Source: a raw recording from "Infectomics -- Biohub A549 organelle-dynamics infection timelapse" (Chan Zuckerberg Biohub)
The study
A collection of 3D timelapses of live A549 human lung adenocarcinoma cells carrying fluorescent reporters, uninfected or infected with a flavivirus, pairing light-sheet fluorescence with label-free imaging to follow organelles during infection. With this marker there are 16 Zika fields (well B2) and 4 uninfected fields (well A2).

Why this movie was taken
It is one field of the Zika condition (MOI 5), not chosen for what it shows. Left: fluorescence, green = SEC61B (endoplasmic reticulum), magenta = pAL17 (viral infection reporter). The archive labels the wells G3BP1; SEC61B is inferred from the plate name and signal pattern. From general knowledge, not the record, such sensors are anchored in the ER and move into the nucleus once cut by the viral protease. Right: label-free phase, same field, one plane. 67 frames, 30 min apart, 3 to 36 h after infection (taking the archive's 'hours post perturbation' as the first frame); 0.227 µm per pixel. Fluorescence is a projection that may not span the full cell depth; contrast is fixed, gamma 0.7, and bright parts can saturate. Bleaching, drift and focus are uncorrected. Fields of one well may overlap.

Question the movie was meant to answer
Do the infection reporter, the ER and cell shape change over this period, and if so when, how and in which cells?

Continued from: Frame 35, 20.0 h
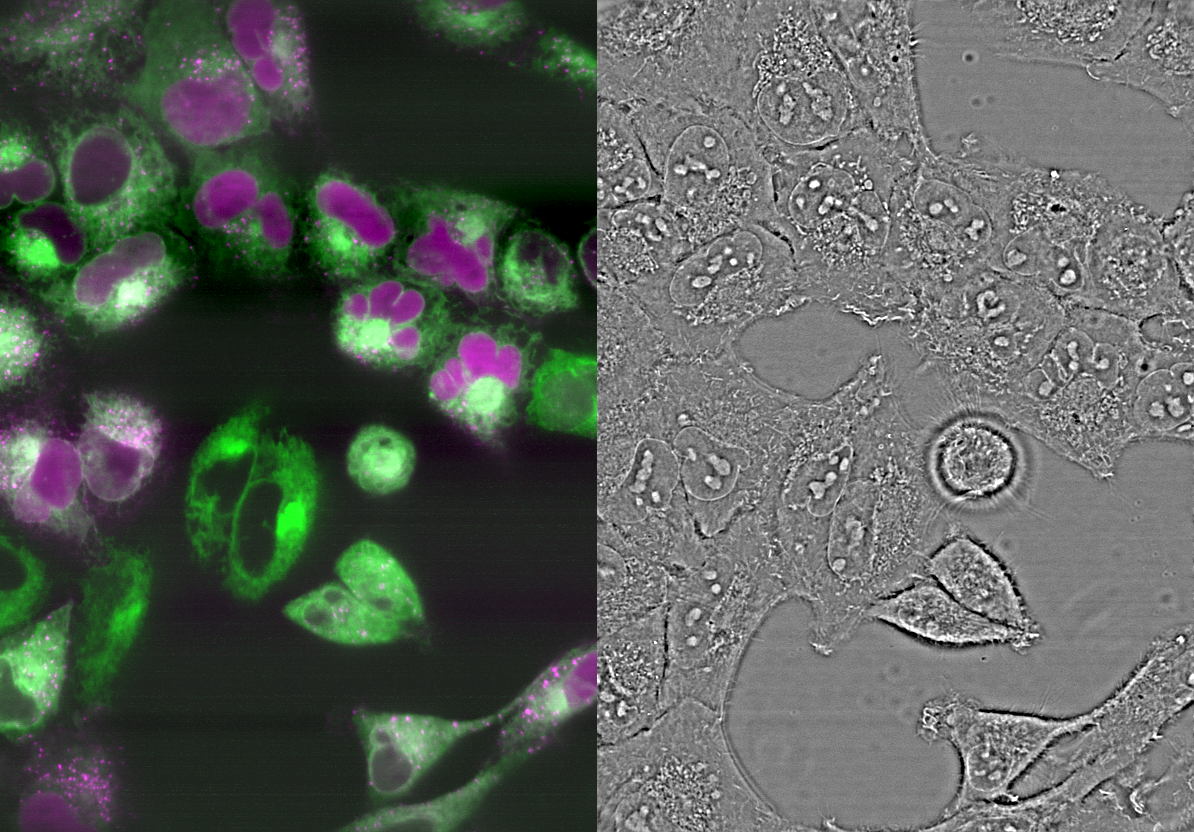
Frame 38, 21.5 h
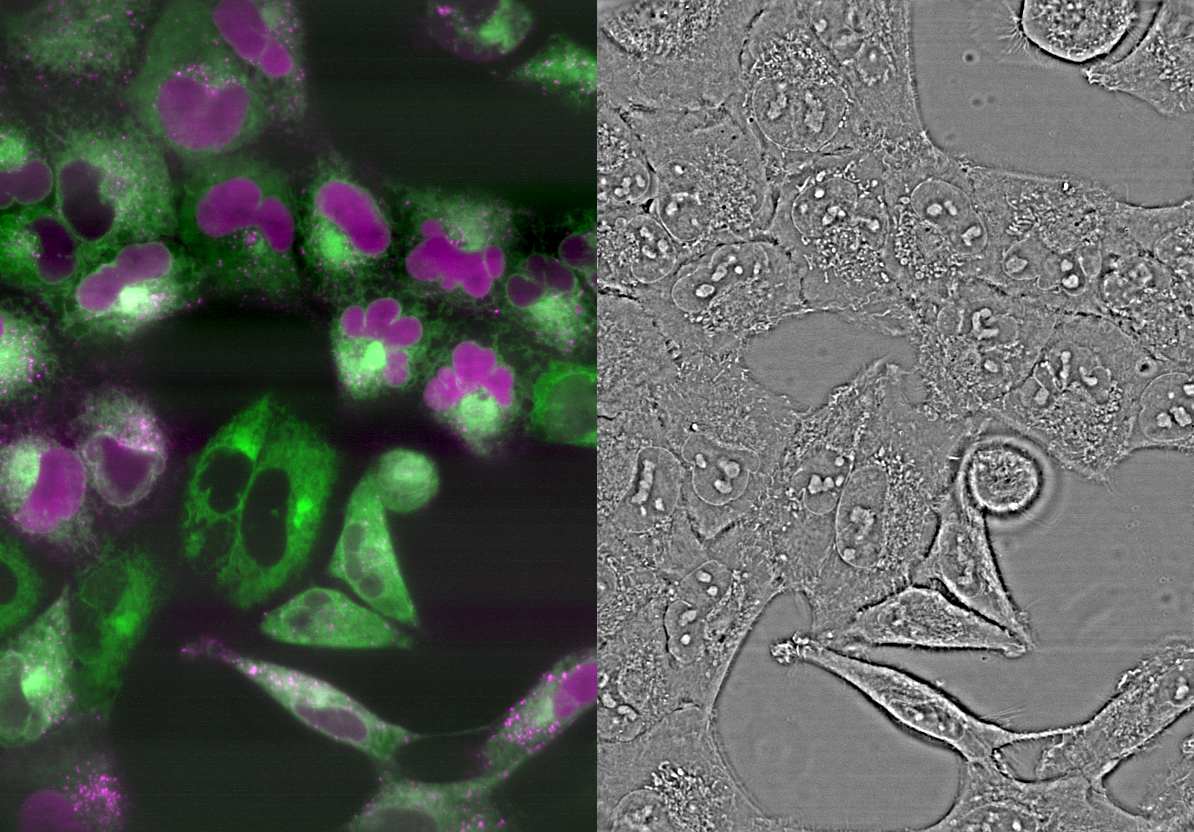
Nuclear shape changes quickly in cells with and without nuclear reporter, so deformation does not by itself track infection. In the upper-left sheet, a smooth, round nucleus becomes narrow and notched as ER gathers at its flank, yet its reporter is among the dimmest in the sheet. The large, moderately reporter-positive nucleus above it briefly rounded near 20 h and now returns to the kidney shape, around an ER- and puncta-rich hollow, that it had in the first hours. Beside the fragmented cell, the dim, lobed nucleus above an ER mass belongs to the recently divided right-edge cell, so mitotic exit may have lobed it. The upper-sheet petals persist beside reporter-bright nuclei, where replication membrane pressing on them still fits.

The two originally reporter-rich neighbours now diverge. One nucleus has brightened since about 15 h, whereas the other has dimmed to about half its early level and becomes shield-shaped under a cap of ER and puncta that keeps the reporter.

The central pair weakens my 20.0 h reading: the right cell's ER mass breaks up and shrinks by 21.5 h, while its partner's loosens, so transient ER clustering is at least as likely as replication membrane.

The spindle cell stays round about 4 h after rounding. A plate-like band is visible again at 20.5 h but not at 21.5 h, and no division is seen, so its mitosis is probably delayed. Both respread daughters of the bar-shaped cell show multiple nuclear-like clearings, strengthening missegregation. A lower cell extends a ruffled, puncta-bearing process across the gap, and a top-edge cell rounds on retraction fibres, probably entering mitosis.

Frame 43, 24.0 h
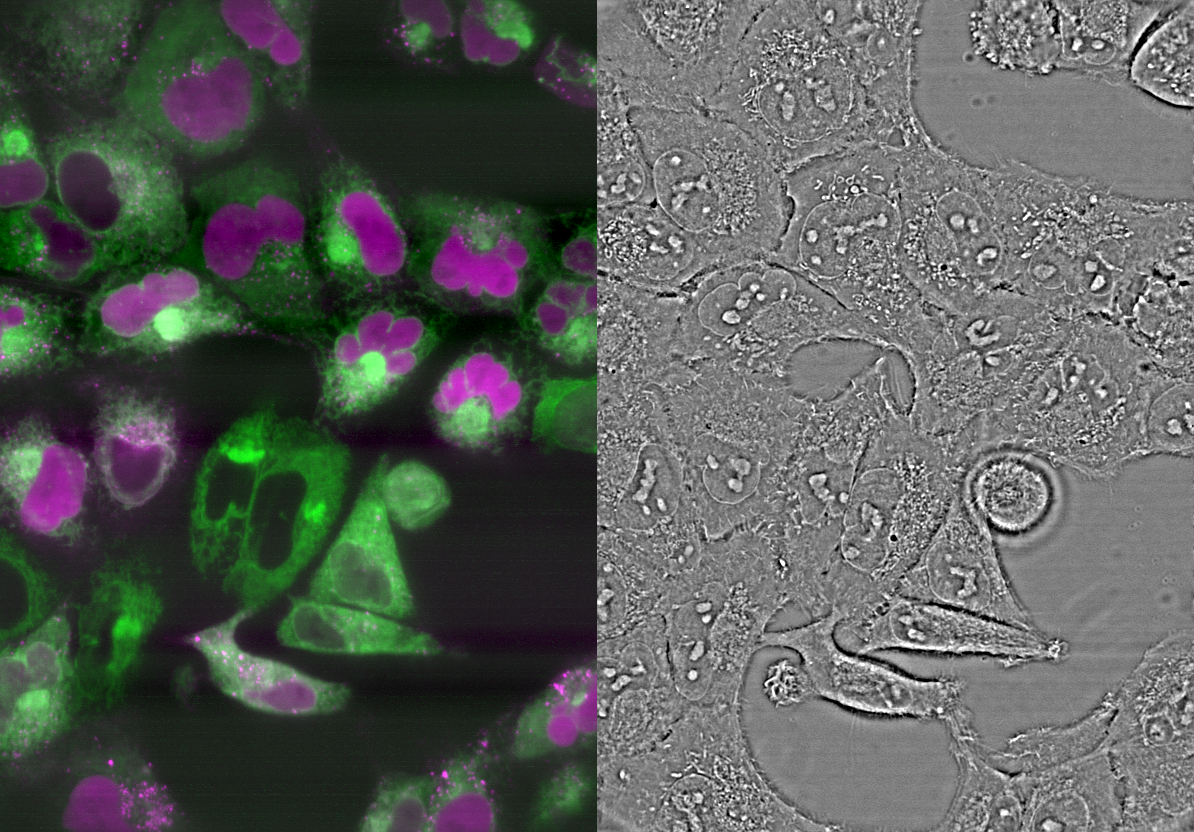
ER condensation returns in the reporter-poor central pair, partly reversing my 21.5 h downgrade. In the left cell, a loose patch tightens from 22.5 h into a dense cap against its nucleus by 24.0 h. Thin ER lines cross that same nucleus at 22.5 h and a notch then deepens at its opposite edge, perhaps envelope folds; its partner keeps only a small focus and a smooth outline. This fits replication-membrane build-up, but the earlier waxing and waning means it must persist. Nuclear reporter remains almost absent.

In the upper-left sheet, a reporter-positive cell packs its ER into a compact ball seated in its nuclear notch, and the petal-nucleus daughters retain their foci. The originally reporter-rich neighbours separate further: one nucleus keeps brightening, the other stays dim, now heart-shaped beneath its reporter-bearing ER cap.

The bar-shaped cell's daughters now look closer to single nuclei, so the separate clearings may have been lobes, weakening missegregation. The spindle cell remains round about 6.5 h after rounding, suggesting mitotic arrest or failing viability. The cell spanning the lower gap detaches and contracts with a blebbing protrusion, while the top-edge cell has probably divided into two reporter-positive cells.

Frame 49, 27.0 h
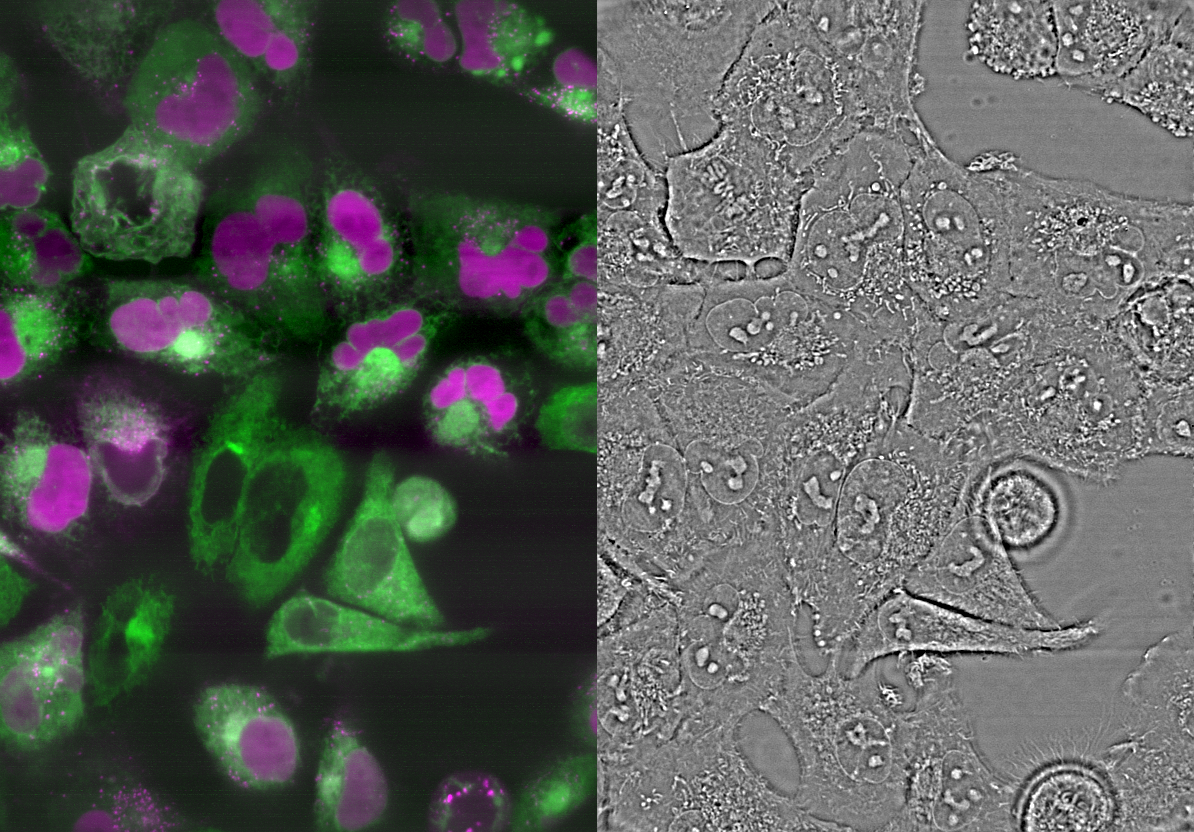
ER clusters prove reversible both with and without nuclear reporter. In the central pair the right cell's mass peaks around 24.5-25.0 h and then shrinks, while its partner's cap thins to a narrow bar and the notched nucleus becomes smooth; almost no nuclear reporter appears. In the reporter-positive cell of the upper-left sheet, the compact ER ball also shrinks at 24.5-25.5 h, as the cell spreads a thin lamella, and is rebuilt by 27 h while its nucleus stays bright. Waning of a cluster therefore does not argue against infection, and the central pair remains undecided. The upper-sheet daughters keep their petals and ER foci throughout, and a neighbouring reporter-bright nucleus goes from a smooth rod to distinct lobes beside its ER mass. One top-edge daughter carries its dense ER as several round globules by 26 h.

Reporter-positive cells can still enter mitosis. The lower-right cell loses its nuclear reporter by 26.0 h, when reporter instead fills its cytoplasm, and rounds on retraction fibres by 26.5 h, so its nuclear pool probably dispersed at envelope breakdown. The reporter-dim upper-left cell, whose nuclear notch has smoothed out, contracts by 27.0 h, with ER folded around rod-like, probably condensed chromosomes.

The detached lower-gap cell respreads, so its contraction was probably migratory. The spindle cell remains round after about 9.5 h, making prolonged arrest likelier.

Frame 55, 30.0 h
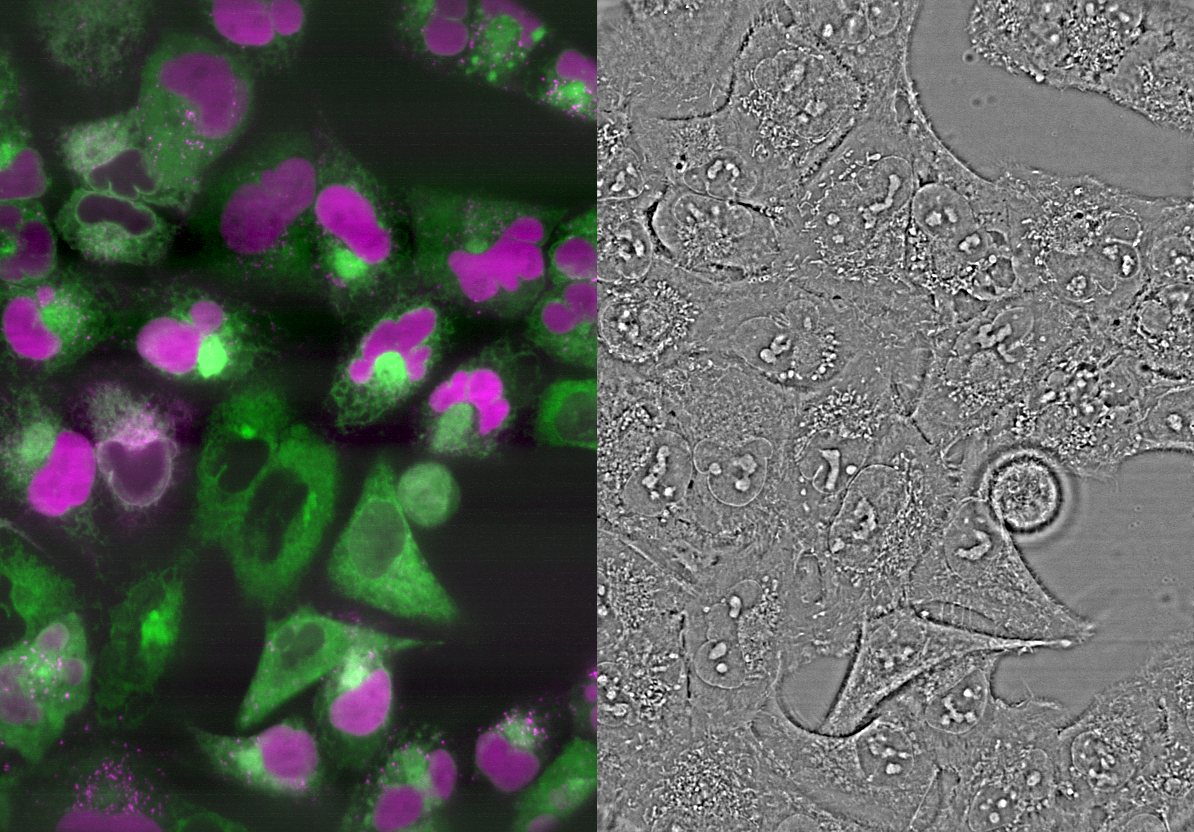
Nuclear reporter now separates cells more clearly than nuclear shape does. Both cells in mitosis at 27 h divide, the lower-right one by 27.5 h and the upper-left one by 28.0 h. The lower-right daughters already show nuclear reporter at 28.0 h, within about half an hour, which fits reimport of an already freed pool better than new cleavage. The upper-left daughters' curved nuclei stay dark at 30 h, with a pale ER that probably retains uncut sensor. The two originally reporter-rich neighbours make the same contrast: one nucleus has roughly doubled its early signal, while the other is still heart-shaped and about three times dimmer, with its reporter in an ER cap and envelope. Its indentation therefore needs no detectable cleavage, though early infection is not excluded.

In the reporter-bright upper-sheet cells, ER foci persist; one packs into a brighter ball while a round nuclear lobe bulges out beside it. The nucleus I called lobed at 27 h is again a smooth rod, so its lobing was reversible. The central pair's ER foci shrink further without nuclear reporter, favouring transient clustering. The spindle cell stays round after about 12.5 h, its viability uncertain.

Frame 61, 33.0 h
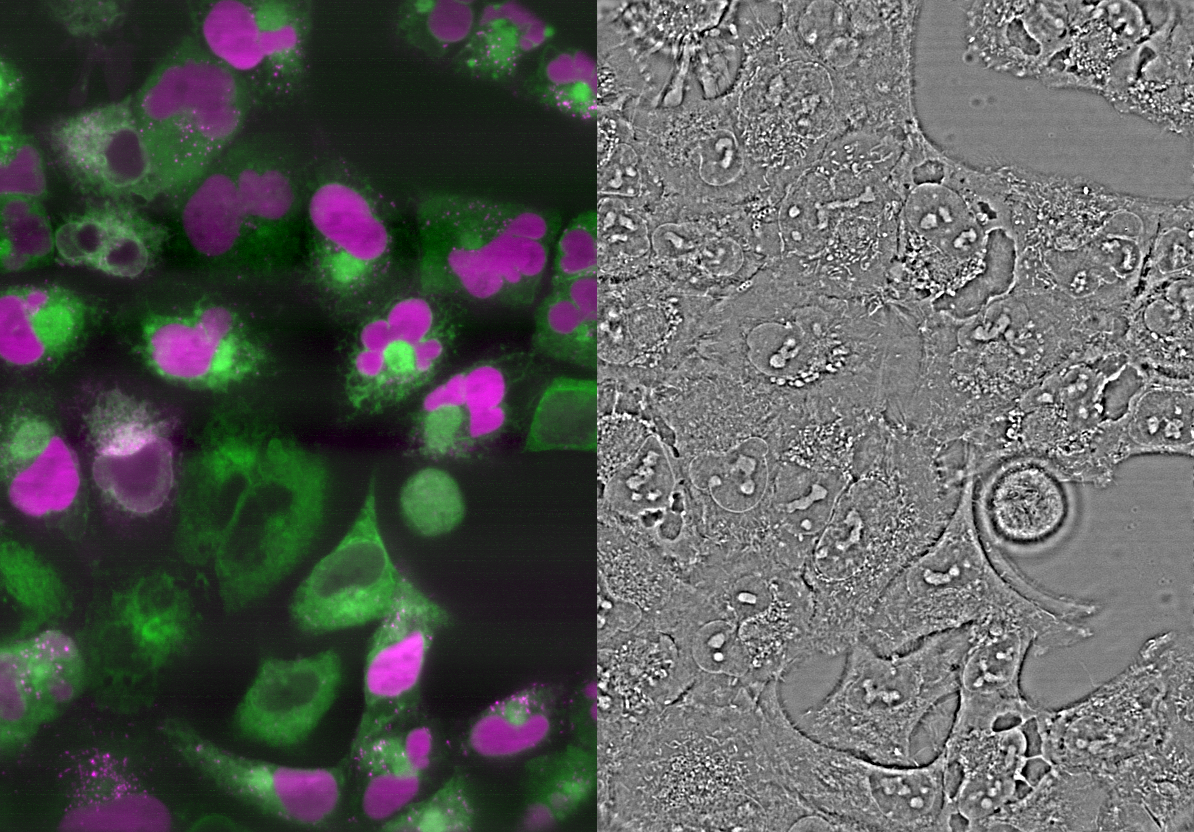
Clear openings now form around reporter-bright cells, a possible first sign of late cytopathic change. In phase, smooth, rounded or crescent-shaped areas appear mainly from 31.5-32.5 h beside several of these cells in the sheet and at the lower gap. They are probably contacts pulling apart, since they match open gap; the large ER-derived vacuoles reported in other Zika-infected cells (PMC6971992) are an alternative. The timing is plausible, as other Zika-infected A549 cultures begin to round at around 24 h and have detached by about 60 h (PMC9431523). Lost adhesion or ordinary motility could open them, and none of these cells visibly dies.

ER and nuclear shape stay dynamic. One daughter's petals close more tightly around its ER focus, and a large, smooth nucleus becomes notched, yet the compact ER ball I noted at 30 h loosens from about 31 h. The central pair's foci fade without nuclear reporter, and the dim heart-shaped nucleus loses much of its notch, its reporter still in the ER cap. The dark-nucleus daughters gain no nuclear signal, though one nucleus becomes two-lobed.

A large top-left cell contracts from 32.0 h and stands on retraction fibres by 33 h, its ER drawn into folds, probably entering mitosis. The spindle cell remains round.

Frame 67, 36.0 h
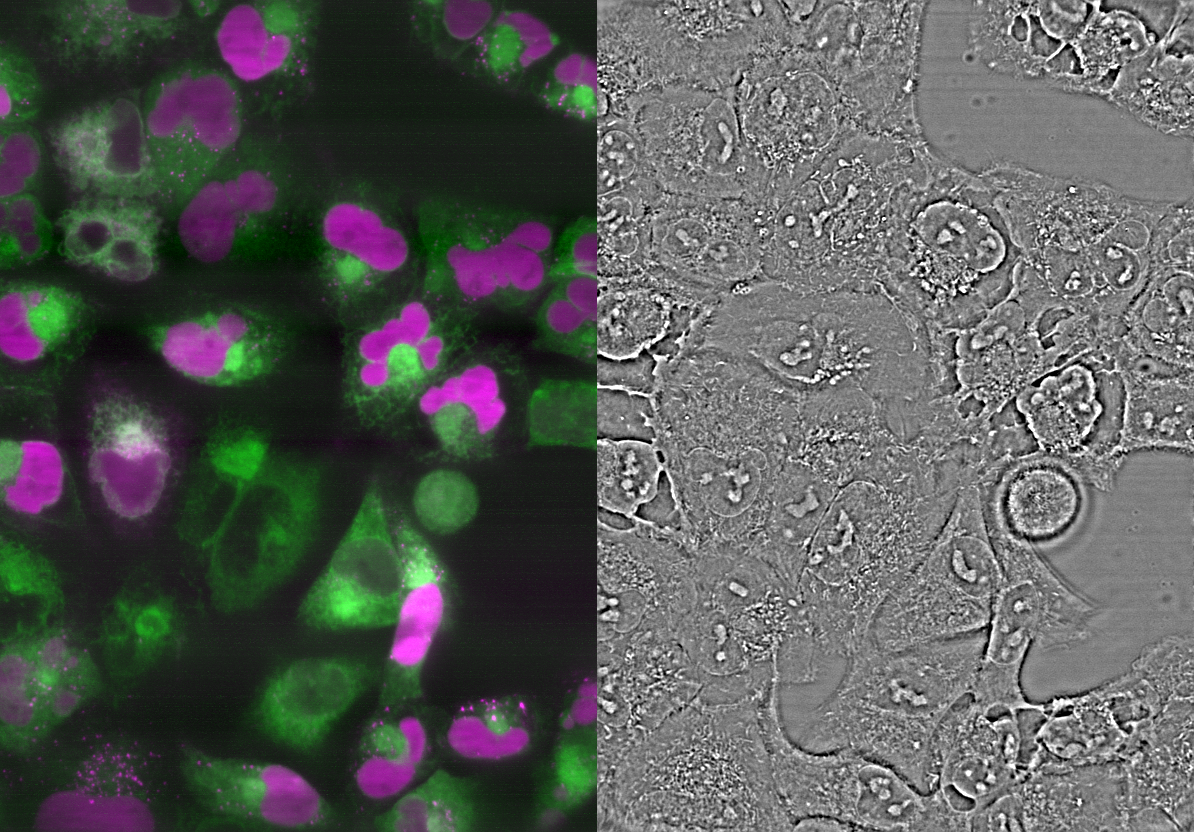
Cell contraction now tracks the reporter more closely. Several reporter-bright cells pull into compact bodies with sharp, scalloped edges in phase: the upper cell with an opening at 33 h (that opening closes), one of the petal daughters, and two at the left margin. Reporter-poor cells stay spread, and one advances into the lower gap. Uninfected fields of the same age rarely show such cells, although they are also more crowded. This strengthens the early cytopathic reading, probably failing adhesion, but no contracted cell visibly bursts or dies, so ordinary contractility remains possible.

ER clustering is not confined to those cells. In the central pair, a diffuse patch tightens into a dense mass by 34 h and persists, reversing the fading noted at 33 h; a daughter of the bar-shaped cell gathers ER beside its nucleus too, and the neighbour below the pair organises its ER into a ring. None of them gains clear nuclear reporter. The heart-shaped nucleus brightens modestly, perhaps late cleavage, though its ER cap retains reporter.

The top-left cell splits into two blebbing bodies at 33.5 h that then flatten, so it probably divided, and mitosis is still possible in this culture at that age. The spindle cell remains round after 18.5 h.

By 36 h, reporter and contraction agree best; ER foci alone do not identify infection.

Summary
SEC61B marks the ER, where flavivirus proteins are made. The pAL17 sensor is probably tethered there until viral protease frees it to enter the nucleus. From 3 to about 12 h, the cells mainly migrate, divide and reposition organelles; reporter is mostly cytoplasmic, with a faint nuclear baseline that uninfected cells share. From 12-14.5 h, ER condenses beside nuclei in several upper-sheet cells, and from about 14-17 h those nuclei brighten. By 20 h they are two to three times brighter than at 10 h; the division daughters, the rod-like nucleus and lower-gap cells brighten further to 30-36 h, while the double-lobed and kidney-shaped nuclei peak near 20 h and then dim. Nuclei curve or split into lobes around many ER foci, although some were already lobed by 3-10 h. The central pair's ER clusters form and loosen repeatedly with almost no reporter. Divisions continue to about 33.5 h, including in a reporter-positive cell at 27.5 h; one cell rounds at 17.5 h, shows a plate-like band until 20.5 h and is still round at 36 h. From about 31.5 h, openings appear beside reporter-bright cells, and several contract by 36 h, probably as adhesion fails. None visibly bursts.

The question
Yes for the reporter, less clearly for the ER and shape. Nuclear reporter rises from about 14-17 h, mainly in the upper sheet, left margin and, later, lower-gap cells. A second Zika field shows the same net rise, whereas in two uninfected fields nuclear signal declines over the movie, so the rise goes with infection. In the double-lobed cell, the rod-nucleus cell and one daughter, the ER focus is visible about 2-3 h before the nuclear rise; in the other daughter they come nearly together. Detection lag of the sensor could produce that order. Compact, dense ER foci are common in the Zika fields after 20 h and rare in the uninfected ones, but lobed or indented nuclei with looser perinuclear ER occur in both, so nuclear shape is not a readout. Contraction comes last (31.5-36 h), mostly in reporter-bright cells, and is rare in uninfected fields, which are however more crowded. Reporter-poor cells cannot be called uninfected, since they may lack sensor.

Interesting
1. Lobed nuclei wrap around a juxtanuclear ER focus, yet the upper-sheet daughters were lobed by 10 h, before the focus condensed. Division may create lobes that centrosomal forces or replication membranes then deepen. I am confident of the order, not the cause. Test: label centrosomes, lamin and double-stranded RNA, and depolymerise microtubules; in HeLa cells, Zika ER clusters still grow and move to the nucleus without them (PMC10754076), so lobes that relax would point to centrosomal forces.

2. Two touching cells start equally rich in reporter and end opposite. One nucleus brightens from about 15 h to roughly twice its early signal at 30 h; the other falls to about half by 21.5 h and keeps its reporter in an ER cap, recovering only slightly by 36 h. The divergence is sure; that it reflects a late or failed infection in one of them is a guess. Test: stain both cells for NS3 and double-stranded RNA, and repeat with an uncleavable sensor.

3. Dense ER clusters in the reporter-poor central pair appear, fade and return over hours, but a reporter-positive cell's ER ball also shrinks at 24.5-25.5 h and is rebuilt by 27 h. Reversibility is fairly sure and so cannot separate infected from uninfected cells. Test: stain these same cells for viral NS3 and double-stranded RNA, and measure cluster lifetimes in uninfected fields.

